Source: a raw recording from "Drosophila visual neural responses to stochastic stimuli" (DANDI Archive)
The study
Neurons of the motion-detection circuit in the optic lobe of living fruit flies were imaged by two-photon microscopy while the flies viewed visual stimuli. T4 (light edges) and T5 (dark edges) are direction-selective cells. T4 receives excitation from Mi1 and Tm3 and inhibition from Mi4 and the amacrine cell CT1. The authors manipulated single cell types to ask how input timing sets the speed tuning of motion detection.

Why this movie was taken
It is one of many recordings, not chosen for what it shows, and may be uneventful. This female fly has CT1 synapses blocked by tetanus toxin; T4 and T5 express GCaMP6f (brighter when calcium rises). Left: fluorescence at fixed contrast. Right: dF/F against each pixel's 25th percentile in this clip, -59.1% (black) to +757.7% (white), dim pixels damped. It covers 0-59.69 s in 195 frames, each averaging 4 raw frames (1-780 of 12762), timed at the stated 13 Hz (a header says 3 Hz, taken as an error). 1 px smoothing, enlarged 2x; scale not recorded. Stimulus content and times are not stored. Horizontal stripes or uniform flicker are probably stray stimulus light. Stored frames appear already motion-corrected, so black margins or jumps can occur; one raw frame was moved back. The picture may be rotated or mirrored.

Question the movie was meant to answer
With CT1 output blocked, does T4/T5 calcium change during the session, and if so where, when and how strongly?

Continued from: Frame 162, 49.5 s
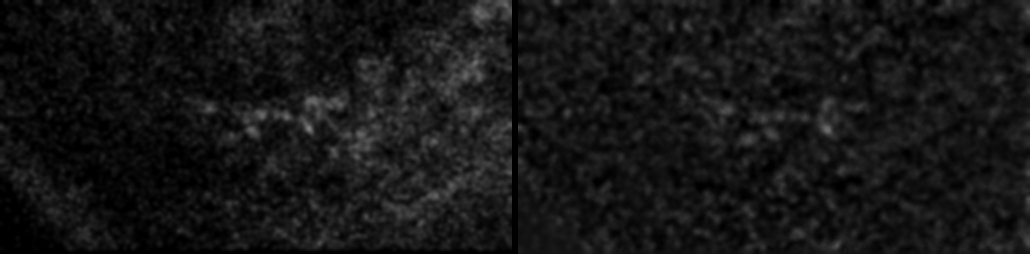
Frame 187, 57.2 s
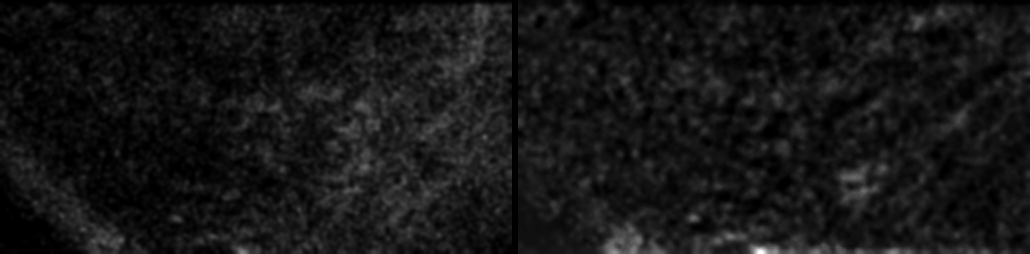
T4/T5 neurites of the oblique band become active for about four seconds, much longer than most local events. By 50.8 s they are bright with clear dF/F in two segments. The outer segment has weakened by 52.0 s, and by 53.5 s the two join into one long streak. The streak then thins at 54.8 s and is nearly gone by 56.0 s. Such an extended response suggests many cells in one neurite sheet or layer, with calcium entering for as long as excitation continues. The stray glow is low and steady throughout, so no change in screen brightness accompanies it; spontaneous activity or local patterns of constant mean brightness are possible.

Movement complicates the edges of this event: the neuropil is displaced at 50.2–50.5, 53.5–53.8 and 56.6–57.2 s. Between these moments it keeps its usual pattern while the band stays bright, so focus alone is unlikely to explain the whole response. Two or three small spots at the site of the old varicosity cluster also gain dF/F, above 400% at their brightest, from 54.2 to 55.4 s, with little raw fluorescence.

By 57.2 s a small striped patch beside the fading band and the opposite rim gain moderate dF/F as the glow begins to rise again; the bright spot at the frame margin may be a motion-correction artefact. Drive and mechanism remain unproven.

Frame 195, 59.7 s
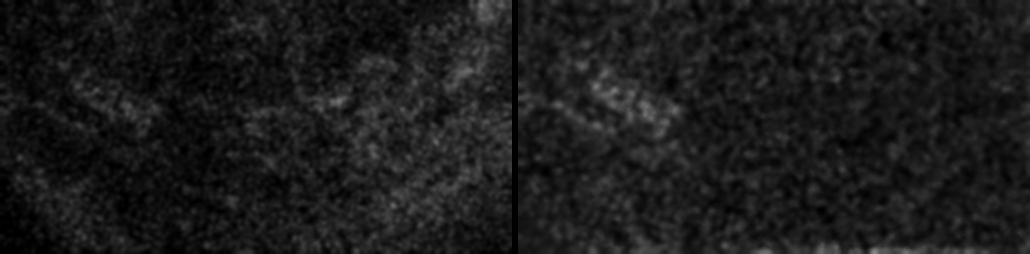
T4/T5 signal moves from the striped patch beside the oblique band to a region on the far side, as the stray glow climbs from about 57 s and the screen probably brightens again. The striped neurites stay raised through 58.2 s, when more parallel strands join them, weaken at 58.5–58.8 s, and show faint strands again at 59.1 s. This could be calcium entry and clearance in successive strands. The rim patch is almost gone by 58.2 s. An oblique neurite now seems to reach the frame margin, so the bright signal there, which I called a possible artefact, may be partly a real process entering view.

By 59.4 s an elongated, beaded group inside the rim has moderate dF/F, and by 59.7 s it has broadened and a fainter parallel strand lies beside it. It lies about where the diffuse patch rose during the first brightening, at 10.8–11.4 s. The tissue is in register by now, so calcium rising in neighbouring columns, probably with a light edge, is likelier than a sheet sliding into focus.

Over the minute, T4/T5 signals were local and intermittent, some exceeding the display range. The strongest sweeps came while the screen was brightening or darkening, as in control flies, so much of the calcium entry is probably visual. Events between those periods, and the effect of CT1 block, remain unexplained.

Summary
T4 and T5 compare excitation with delayed, spatially offset inhibition, so edges moving in the preferred direction depolarise them and let calcium in. GCaMP6f reports that calcium; here tetanus toxin should remove CT1's output while sparing Mi4's inhibition of T4. Apart from a small group at 0.3–1.2 s, the population was quiet until about 8 s. A uniform glow, equally strong outside the tissue and so probably stray display light, then rose at about 8–12 s, fell at 21.5–25.5 s, rose at 33–38 s, fell at 45–50.5 s and began rising near 57 s. The main sweeps fall within or just after these ramps. Activity crossed from the far side into one varicosity cluster at 10.8–13.2 s and beyond it at 13.5 s; the cluster and opposite rim responded at 23.1–24.9 s; a separate mid-field arbor was crossed in reverse at 34.2–35.7 and again at 46.2–48.0 s; a far-side group rose at 59.4–59.7 s. Between ramps the cluster rose weakly at 20.3 s and clearly at 40.3–40.6 s, an oval patch at 30.8–32.6 s, an arbor beside the cluster at 39.4 s, and the oblique band at 50.8–54.8 s. An event at 43.1–43.4 s coincided with a change of plane. Most of the neuropil stayed near baseline.

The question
Yes, in part. T4/T5 calcium does change with CT1 output blocked. It is local, intermittent and recurrent, reaches the display ceiling (11.7–13.2, 24.0–24.6, 31.7, 34.5–35.1, 46.8–47.1 s, and at 43.1–43.7 s when movement confounds it), and is moderate in the band, rim and far-side groups. The diffuse rise of dF/F over dim neuropil at about 10–22 and 35–47 s is stray light, not calcium. About 70% of the active area falls in the 40% of time around the display ramps. Three control flies recorded on the same timetable have 82–100% there, and one without a CT1 block shows sweeps at nearly the same times, each reversed in the second pair as here. Visual drive, by light edges at 8–13 and 33–36 s and dark edges at 22–25 and 45–48 s, is therefore likely for the main sweeps, although the stimulus itself is inferred. Peaks cannot be measured where saturated. The extra activity between ramps cannot be assigned to CT1 loss, because imaging planes differ and one control also has some.

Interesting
First, the sweeps reverse. The first light ramp carries activity toward the oblique band and the second away from it, and the second dark ramp also runs away. This suits edges crossing a retinotopic map in opposite directions. Other work describes T4/T5 terminals in the lobula plate as a topographic map [PMC5047565], though this plane is unidentified. Confidence is moderate to high. The logged stimulus, with and without CT1 block, would test whether null-direction responses grow.

Second, one small cluster recurs: its varicosities keep the same arrangement at 12.9, 20.3, 23.4–24.6 and 40.6 s. The arbors at 34.5 and 46.8 s are a different site. The cluster could be the terminal of one cell or a few, driven by both brightening and darkening if T4 and T5 terminals overlap there. Confidence in the recurrence is high. T4- or T5-specific drivers would separate the sources.

Third, some activity has no matching change in screen brightness, notably the oval patch at 31.7 s and the band, which stays bright for four seconds while sweep peaks at a site last about a second. It could be spontaneous, released from CT1 inhibition, driven by unseen local contrast, or partly focal. Confidence is low. Volumetric imaging with a calcium-insensitive label, in darkness, in blocked and control flies, would test it.

